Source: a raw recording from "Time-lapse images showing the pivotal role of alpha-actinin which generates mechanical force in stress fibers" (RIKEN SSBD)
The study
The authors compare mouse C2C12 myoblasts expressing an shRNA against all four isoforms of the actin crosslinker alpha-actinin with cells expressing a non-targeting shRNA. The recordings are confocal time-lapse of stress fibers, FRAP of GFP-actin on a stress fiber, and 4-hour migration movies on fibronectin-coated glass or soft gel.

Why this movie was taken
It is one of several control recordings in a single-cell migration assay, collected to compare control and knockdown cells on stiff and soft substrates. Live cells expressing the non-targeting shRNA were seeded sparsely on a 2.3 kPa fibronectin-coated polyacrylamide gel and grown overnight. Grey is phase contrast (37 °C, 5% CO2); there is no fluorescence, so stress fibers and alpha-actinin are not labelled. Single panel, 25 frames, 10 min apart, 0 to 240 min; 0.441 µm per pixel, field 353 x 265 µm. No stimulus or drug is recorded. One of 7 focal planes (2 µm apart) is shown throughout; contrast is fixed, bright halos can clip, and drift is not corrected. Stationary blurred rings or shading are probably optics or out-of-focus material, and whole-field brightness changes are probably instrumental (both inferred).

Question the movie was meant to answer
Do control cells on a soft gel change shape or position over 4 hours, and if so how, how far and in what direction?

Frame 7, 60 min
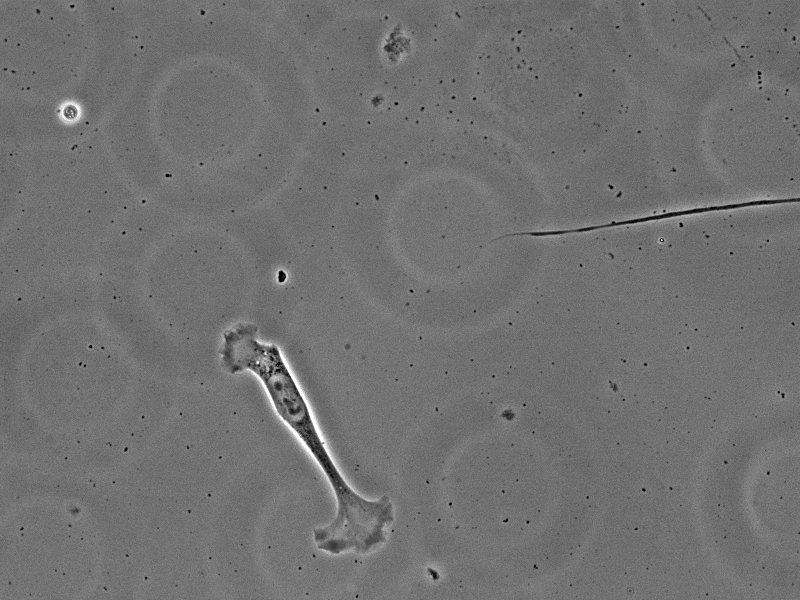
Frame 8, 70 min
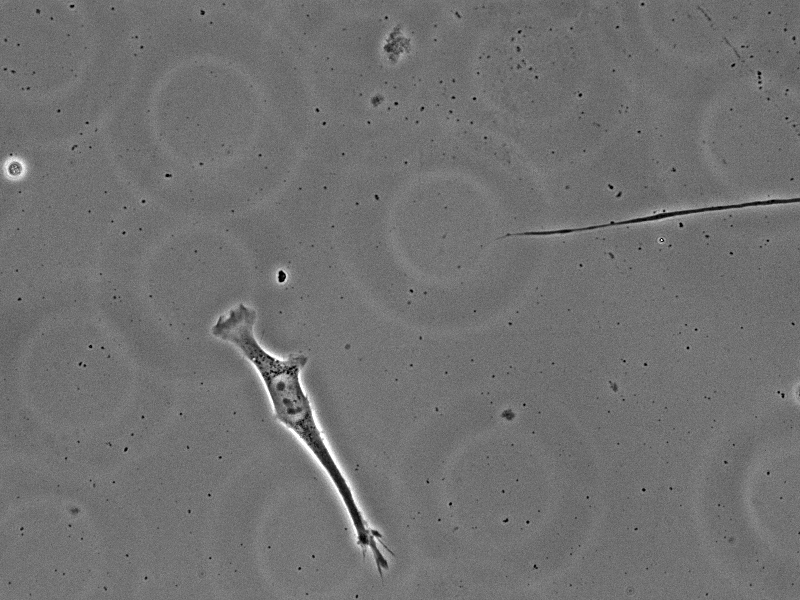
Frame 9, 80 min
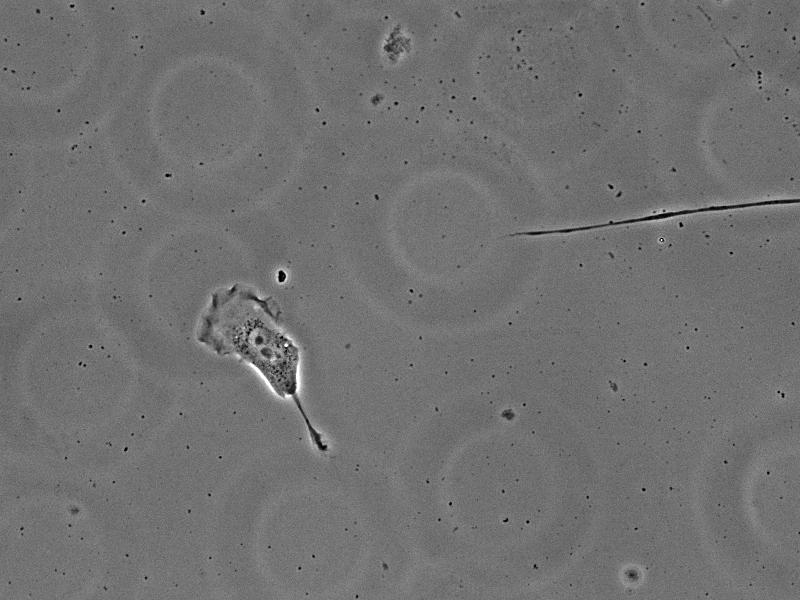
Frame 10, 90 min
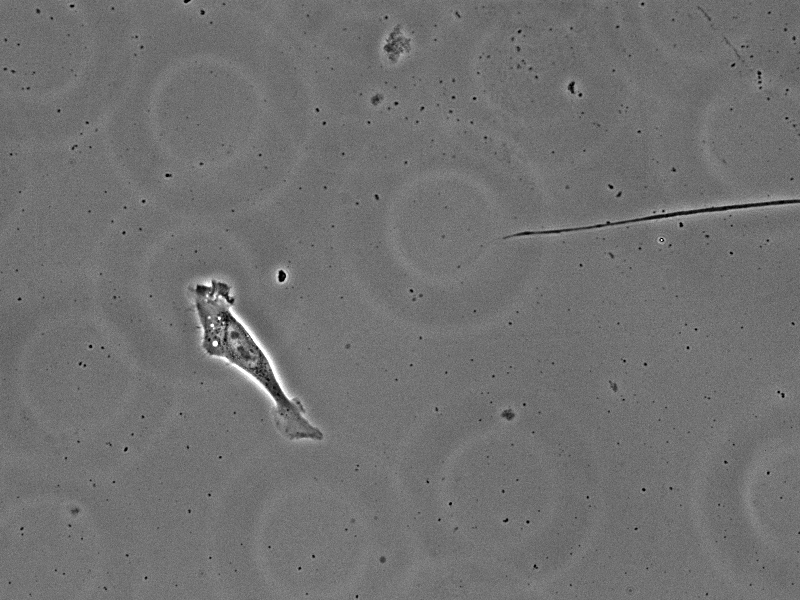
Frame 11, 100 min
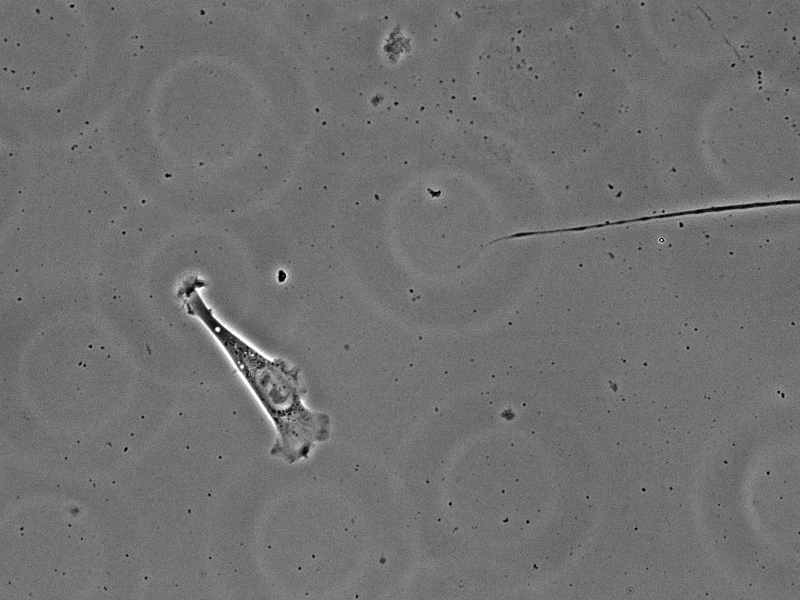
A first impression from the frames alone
A stereotyped cycle: broad lamella, then a dark spiky cap or stalk, then recoil of that pole. Frames: three times the pole with a sheet roughly 40 µm wide condenses into a dark, narrow, spiky or folded end, then lets go and recoils 20–30 min after the broad stage. The sequences are 60 (broad), 70 (dark stalk), 80 min (recoil); 80 (broad), 90–100 (folded cap), 110 min (recoil); and 150 (broad), 160 (spiky cap), 170 min (recoil). The biggest protrusion is therefore the next pole to lose, the opposite of a simple winner-takes-all front. At 240 min the nuclear-end lamella has just entered the dark-stalk stage, so the pattern predicts recoil there soon after the movie ends. Inference: a wide, weakly anchored sheet on a soft gel may exhaust actin or membrane, or accumulate RhoA–myosin activity, past a size limit. The notes describe each event but not the ordered cycle. It is one cell with three repeats, and the narrow held tail at 150 min shows that a thin stalk alone does not mean release.

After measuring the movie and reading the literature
Broad cell fronts narrow before snapping back
In one control muscle-precursor cell on a soft gel, all four large snap-backs of a cell end started from a thin tip, three of the four after a sheet about 40 µm wide, but how wide a sheet was did not reliably predict which end would let go.

The test that the claim most needs, whether sheet width predicts loss across many cells, was not run: the outlines failed and widths were read by eye in one cell. In that cell it gave no support. No adhesion or signalling test is possible in phase contrast.

A control myoblast on a soft gel keeps putting out broad sheets at one end or the other and keeps losing them. The three named sequences are there. The lower pole goes from 40 µm wide at 60 min to 7 µm at 70 min and retracts 58 µm by 80 min. The upper pole goes from 41 µm at 80 min to 10 µm at 100 min and retracts 66 µm by 110 min. The lower pole goes from 41 µm at 150 min to 13 µm at 160 min and retracts 52 µm by 170 min. A fourth recoil, 27 µm at 40-50 min, followed only a 26 µm sheet. Drift is at most about 0.3 pixel and one plane is shown throughout, so these are cell movements; but focus can change how dark a tip looks, and 10-min sampling can turn smooth narrowing into three steps.

Size as the trigger is not supported. Sheets of 54 µm (40 min) and 51 µm (110 min) did not recoil within 30 min, and one of 33-40 µm lasted from 190 to 230 min. Recoil within 30 min followed 4 of 11 wide pole-frames and 8 of 30 narrower ones; 48% of time shifts did as well. That leans slightly the claimed way, and four events cannot exclude a weak effect. All four recoils started from tips of 3-13 µm, yet 8 of 12 such pole-frames did not recoil in the next step, and one wide sheet withdrew 18 µm, just under the cut-off. Tip darkness predicted nothing. At 240 min it is the far sheet, not that beside the nucleus, that has become stalks.

By eye, 2 of 5 other movies, both controls, show fans that become stalks and withdraw. Against a fixed order, one control front pulled in with no stalk seen, and a knockdown cell kept a broad front for about 100 min.

The best reading is ordinary lamella turnover, an inference. The nearest paper opened, PMC5436877, already describes lamellipodia that grow and contract in antiphase through contact-dependent RhoA feedback; PMC8942371 describes Rac1 limits on protrusions on gel. At most the narrow-tip stage in this cell type remains new. The source paper was not found.

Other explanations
Size-limited collapse, with a wide sheet exhausting actin or membrane or building up RhoA-myosin (about 8%). For: 3 of 4 recoils followed a sheet of about 40 µm, and wide frames lean the right way (4/11 against 8/30). Against: sheets of 54, 51 and 33-40 µm without recoil in 30 min; shift check 48%. Mechanism not measurable.
Antiphase competition of two poles (about 8% as the main driver). For: the other pole widened in 2 of 4 recoils (N 20 to 41 µm at 80 min; S 26 to 51 µm at 110 min). Against: S narrowed from 54 to 28 µm at 50 min, and no other pole widened at 170 min.
Artefact (about 2%). One focal plane is shown throughout this movie and drift is small, so focus or projection cannot make retractions of 27-66 µm. Single-plane focus can alter how dark a tip looks, and 10-min sampling can make continuous narrowing look like three steps.
Rounding for division (about 2%). Against: nucleus visible and cell flat at 110 and 170 min, unlike round bright cells in NTonGel_2 and ACTKDonGel_5. In NTonGel_2 the scored cell rounded near 180 min, an hour after its last sequence.

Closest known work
Nearest: PMC5436877 (opened, passages), a model based on melanoma cells on fibronectin-coated post arrays. Lamellipodia are persistent, random or oscillating in antiphase; contact area raises ECM signalling, which activates RhoA and feeds back on the lamella. Same: growth then contraction at opposite poles, and close to the mechanism guessed here. Differs: cell, topography, signalling read-out; no narrow-cap stage in the passages read. Left as new: at most the narrow-tip stage before release in C2C12 cells on gel, in one measured cell.
PMC8942371 (opened, passages): HT1080 cells on collagen-coated 6.9 kPa gel; high RhoA-GTP precedes retraction, Rac1 restricts protrusion size and durability. Differs: 1 µm edge windows, biosensors.
PMC4167701 (opened, passages): fibroblasts on 7.4 kPa fibronectin gel; poorly adhering edges ruffle; it cites earlier work that cyclic protrusion and retraction occur only on rigid gel. Differs: spreading cells, small scale.
PMC12752515 (opened, passages): Rap2 limits RhoA-driven ruffle retraction in breast cancer cells. Differs: molecular perturbation.
PMC3914813 (not opened; abstract): transient lamellipodia; a lasting one can lead. PMC7153896 (not opened; abstract): quasi-periodic reversals on microlanes.

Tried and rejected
Two automatic outlines took in halo and debris; their areas and widths were not used. Tip darkness as a predictor: no relation. 'Wider pole loses': not supported at 20 or 30 min; the 10-min window is not a fair test. Drift and clipping excluded. Other movies scored only by eye. Not run: automated, blinded scoring of many cells.

